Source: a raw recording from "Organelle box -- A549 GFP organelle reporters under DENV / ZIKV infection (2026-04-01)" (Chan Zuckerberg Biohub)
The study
Live human lung adenocarcinoma A549 cells, each well carrying one GFP-tagged organelle marker (SEC61B, TOMM20, EEA1 or CLTA), were imaged in 3D on a spinning-disk confocal. Wells were uninfected or given Dengue or Zika virus, so that organelles could be followed over time in each condition.

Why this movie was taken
It is one of 18 SEC61B fields from the Dengue wells (A3, A4); this one is from A4. Nobody chose it for what it shows. Left: GFP-SEC61B, marking endoplasmic reticulum, a maximum projection that may not span the whole cell depth; gamma 0.7, fixed contrast, brightest parts can saturate. Right: label-free phase, one plane. Scale 0.352 µm per pixel. Four frames, at 0, 6, 12 and 18 h after the first; filming began a few hours after virus was added, exact delay and dose not given. No channel reports which cells are infected, and virtual-stain channels are not shown. Cells can move, divide or detach unseen between frames. Bleaching, drift and focus are uncorrected. Fields of one well may overlap and are not independent replicates.

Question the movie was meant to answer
In a Dengue-exposed well, do the ER marker's distribution and brightness, and the cells' shape and number, change over 18 h, or stay as they were, compared with uninfected and Zika wells?

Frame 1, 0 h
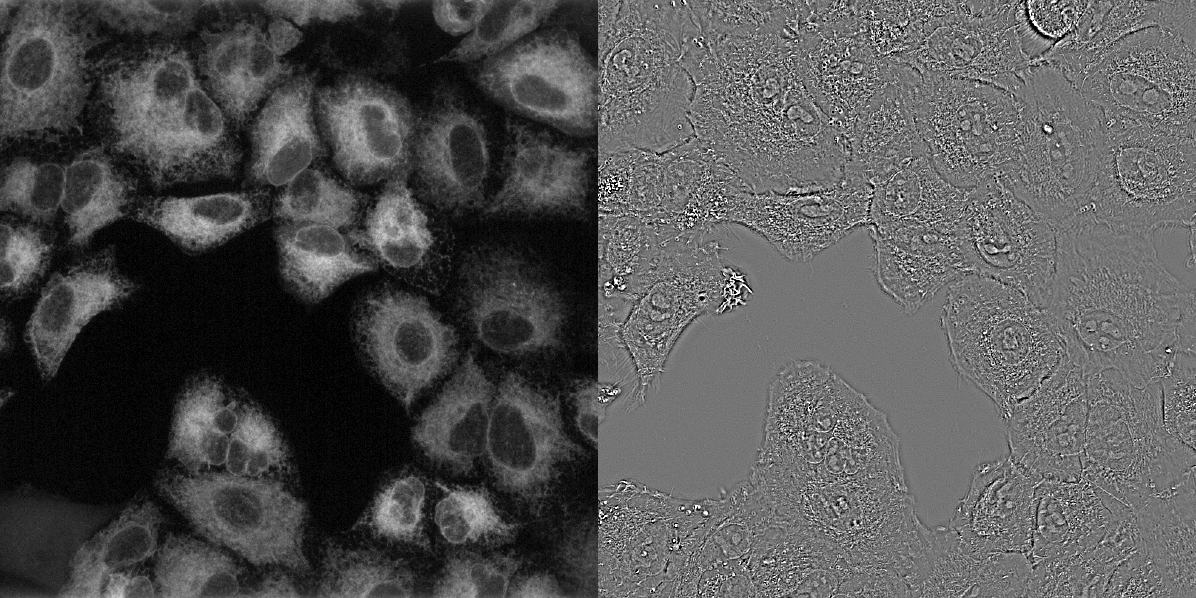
These A549 cells, an epithelial line from human lung adenocarcinoma, form a patchy sheet around a cell-free gap, and their endoplasmic reticulum (ER) still looks conventionally organised. SEC61B is a tail-anchored subunit of the translocon, the channel that threads new secretory and membrane proteins into the ER. The GFP tag therefore traces the membrane where Dengue would work: in other studies, the viral polyprotein is translated and inserted here, and ER membrane is folded into replication compartments. The experiment asks whether that burden visibly rearranges the ER or harms the cells.

In most cells the ER is densest around the nucleus and thins into a lacy network toward the edge, and it continues into the nuclear envelope as a fine rim. Brightness varies between neighbours, probably through unequal reporter expression and cell thickness, so a bright cell need not be an infected one. At the tip bordering the gap, several small nuclear compartments lie together, but a dark cleft separates two ER masses there, so these are probably two closely apposed cells with lobed nuclei; phase shows no clear border, and one multinucleate cell remains possible. Lobed nuclei also occur in uninfected wells of this line. Phase shows mostly flat, spread cells with clear nucleoli, plus a rounded one at the top whose ER rings a cleared centre, which favours division. Nothing here identifies infection, and after only a few hours little ER remodelling would be expected.

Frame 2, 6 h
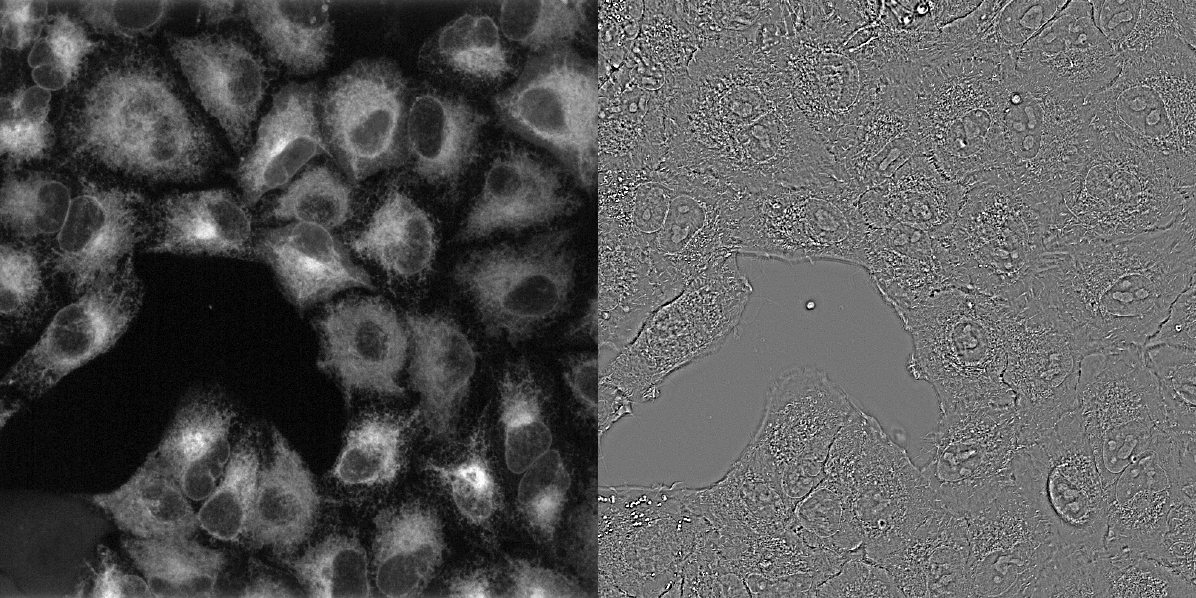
The sheet is closing its gap, and the ER in some cells has become more concentrated beside the nucleus. Bordering cells spread and move inward while staying attached to neighbours, so the free space shrinks by over a third, from about 5,900 to 3,700 µm², with no obvious cell loss. The concave free edge could reflect tension along the border, though actin is not labelled.

At the lower margin, two dim cells now flank a brighter pair that a clear phase border divides. A dark inclusion identifies one dim cell as the dim cell seen there before; the other is probably the neighbour that lay below it, which has left its old place and moved toward the gap. Rearrangement explains the group without a division. At lower right one cell has rounded, but its nuclear envelope and nucleoli are intact, so it is not in mid-mitosis; it has shortened or partly detached, and carries one of the brightest ER patches.

Several cells, including two along the gap's upper edge, now have a bright SEC61B patch next to the nucleus, while many neighbours keep an even network. Dengue-driven ER remodelling could do this; in another reporter study, Dengue protease activity became visible about 8 h after infection and rose together with perinuclear ER signal (PMC9640912). Migration, polarisation or thicker cytoplasm could also contribute, but uninfected cells closing similar gaps rarely show such patches.

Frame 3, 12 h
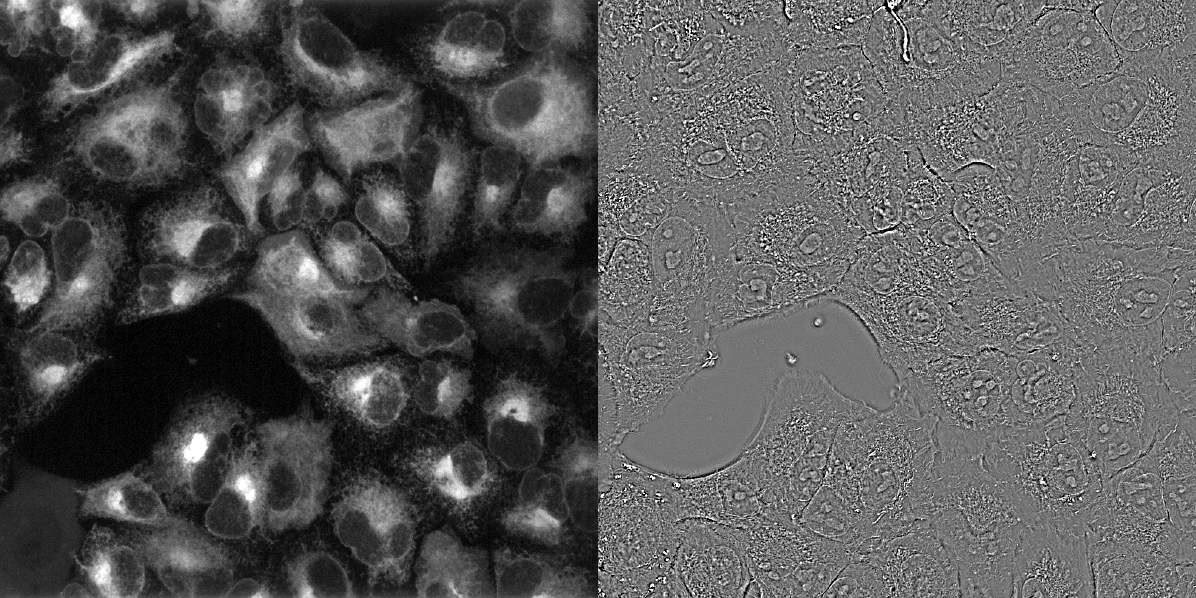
The ER is condensing into compact masses beside the nucleus in many cells, the strongest sign so far of organelle remodelling. Areas of very bright SEC61B now hold about 15% of the field's signal, against 7% at 6 h, while mean signal per cell-covered area is unchanged, so redistribution is the main change. The lobed-nucleus cell at the lower margin shows this best: its bright patch has grown from about 40 to 70 µm² and become saturated while its outer network has dimmed, suggesting that membrane or SEC61B moved inward, perhaps with new ER added. Similar patches appear in cells far from the gap, which weakens migration as the whole explanation. Several nuclei curve around them, but lobed nuclei also occur in uninfected wells.

In other studies, flaviviruses including Dengue gather ER into large perinuclear replication compartments (PMC10754076), so infection is a plausible cause. Uninfected wells at the same stage crowd and close gaps without forming these masses, which supports it, although infection is not reported cell by cell. Of the two dim cells flanking the lower pair, one now has a patch and the other keeps an even ER, as uneven infection would predict.

The gap has halved again and cells stay flat, without widespread death. Above it, two small adjacent cells lie where a single cell with an even network stood at 6 h, so a division is likely. The rounded cell at lower right is gone; a flat cell with a bright ER patch nearby suggests it respread.

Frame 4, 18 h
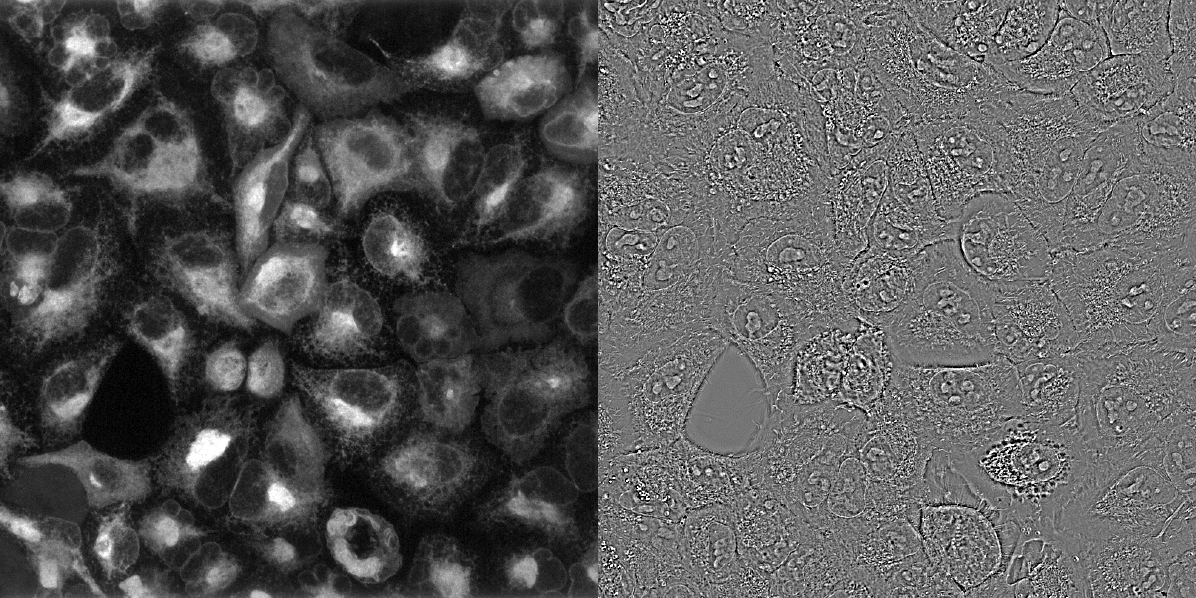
The perinuclear ER masses persist and in some cells grow, while the sheet has almost closed its gap, now about 450 µm². In the lower-margin cell, the saturated SEC61B patch nearly doubles, from about 70 to 125 µm², and still presses against the nucleus. The rest of its ER keeps dimming: it loses roughly three quarters of what the patch visibly gains. Inward redistribution therefore explains much of the growth; some new membrane or SEC61B may be added, but saturation hides how much. Its dim neighbour still has a mostly even ER, so the response remains cell-specific. Uninfected wells after the same 18 h, also crowded, have no comparable masses, so exposure to Dengue is the likeliest cause, though no marker shows which cells are infected.

Two small, rounded cells pressed together beside the gap, with ER throughout, are probably recent daughters. Near the bottom, a rounded cell has its ER in a ring around a cleared centre, with no nuclear outline or nucleoli in phase. This is most likely mitosis, when the ER is kept out of the spindle region; rounded cells in uninfected wells are similar, but here the ER is bright and lopsided, as if the dense mass persisted into division. A nearby cell is granular with blebs, yet keeps its nucleus and a lacy ER: a stressed or early dying cell rather than a mitotic one. At the left edge, the small dense cell seen at 12 h is gone and rounded, SEC61B-bright fragments lie nearby, possibly its remains. Most cells remain spread, so any toxicity is limited by 18 h.

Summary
SEC61B belongs to the ER's protein-threading channel, so it traces membrane that Dengue would use to make its proteins. In other studies the virus also folds this membrane into replication compartments near the nucleus. At 0 h most cells had a conventional ER, denser around the nucleus and lacy toward the edge. By 6 h some had a bright patch beside the nucleus. By 12 h patches were common and more compact, and at 18 h they persisted across the field. The share of SEC61B signal in very bright areas rose from about 3% to 7, 15 and 16%, while mean signal per cell-covered area hardly changed. In the cell with the largest patch, the outer network dimmed as the patch grew, so inward redistribution is the main change, perhaps with some new membrane. A minority of cells kept an even, dimmer ER.

Meanwhile the sheet nearly filled its gap, from about 5,900 to 450 µm², through spreading, inward movement and division; two paired round cells at 18 h look like daughters and a third rounded cell is probably in mitosis. Most cells stayed flat. One blebbed cell and some ER fragments at 18 h suggest a little stress or death.

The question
Largely answered for the wells compared. SEC61B distribution changed, from spread networks to juxtanuclear masses, beginning at 6 h. A second field of this well and one from the other Dengue well did the same by 12 h. One field from each of two uninfected wells did not, although their cells also divided, crowded and closed gaps under the same imaging; there the very bright share stayed below 5% and did not rise. Crowding, migration or imaging alone is therefore an unlikely cause. One Zika field differed again: by 12 to 18 h a cluster of cells had a hazy SEC61B signal with a small bright spot by the nucleus, and some had rim-bright rounded bodies at 18 h.

Cell number rose from about 36 to 56 by rough count, although cells can enter or leave the field. Most shapes stayed flat. Local brightness rose, but saturation, uncorrected focus and maximum projection prevent a reliable measure of total ER.

What remains open is cause within single cells: no channel shows infection, so it is unknown whether patched cells are the infected ones. Few wells were compared, and fields of one well are not independent.

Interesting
1. At 12 and 18 h several nuclei form petal-like lobes around a central ER patch. Lobed nuclei cupping ordinary ER also occur in uninfected wells, so the lobing is not specific to Dengue; the dense mass is what is added. Microtubules might draw ER inward, but in Zika-infected cells inward movement of ER clusters continued under nocodazole (PMC10754076). Staining for lamin, pericentrin, tubulin and viral NS3, with and without nocodazole, would test this for Dengue.

2. The brightest masses might be stacked ER helped by the tag. Weak interactions between fluorescent tags on proteins such as Sec61 have been proposed to stack ER, although this is disputed for calnexin (PMC2737311). Uninfected cells with the same tag lacked the masses, so the tag alone is not enough; it could still exaggerate a viral effect. A strictly monomeric tag, an untagged ER antibody and electron microscopy would separate the two.

3. At 12 h one right-hand cell has a small, round SEC61B-poor spot inside its bright mass. Another cell here at 6 h and cells in other Dengue fields at 18 h have similar hollows, so it may recur. It could be a vacuole, a lipid droplet, the Golgi or the centrosome region. Dyes or markers for each, imaged as single planes every few minutes, would identify it.

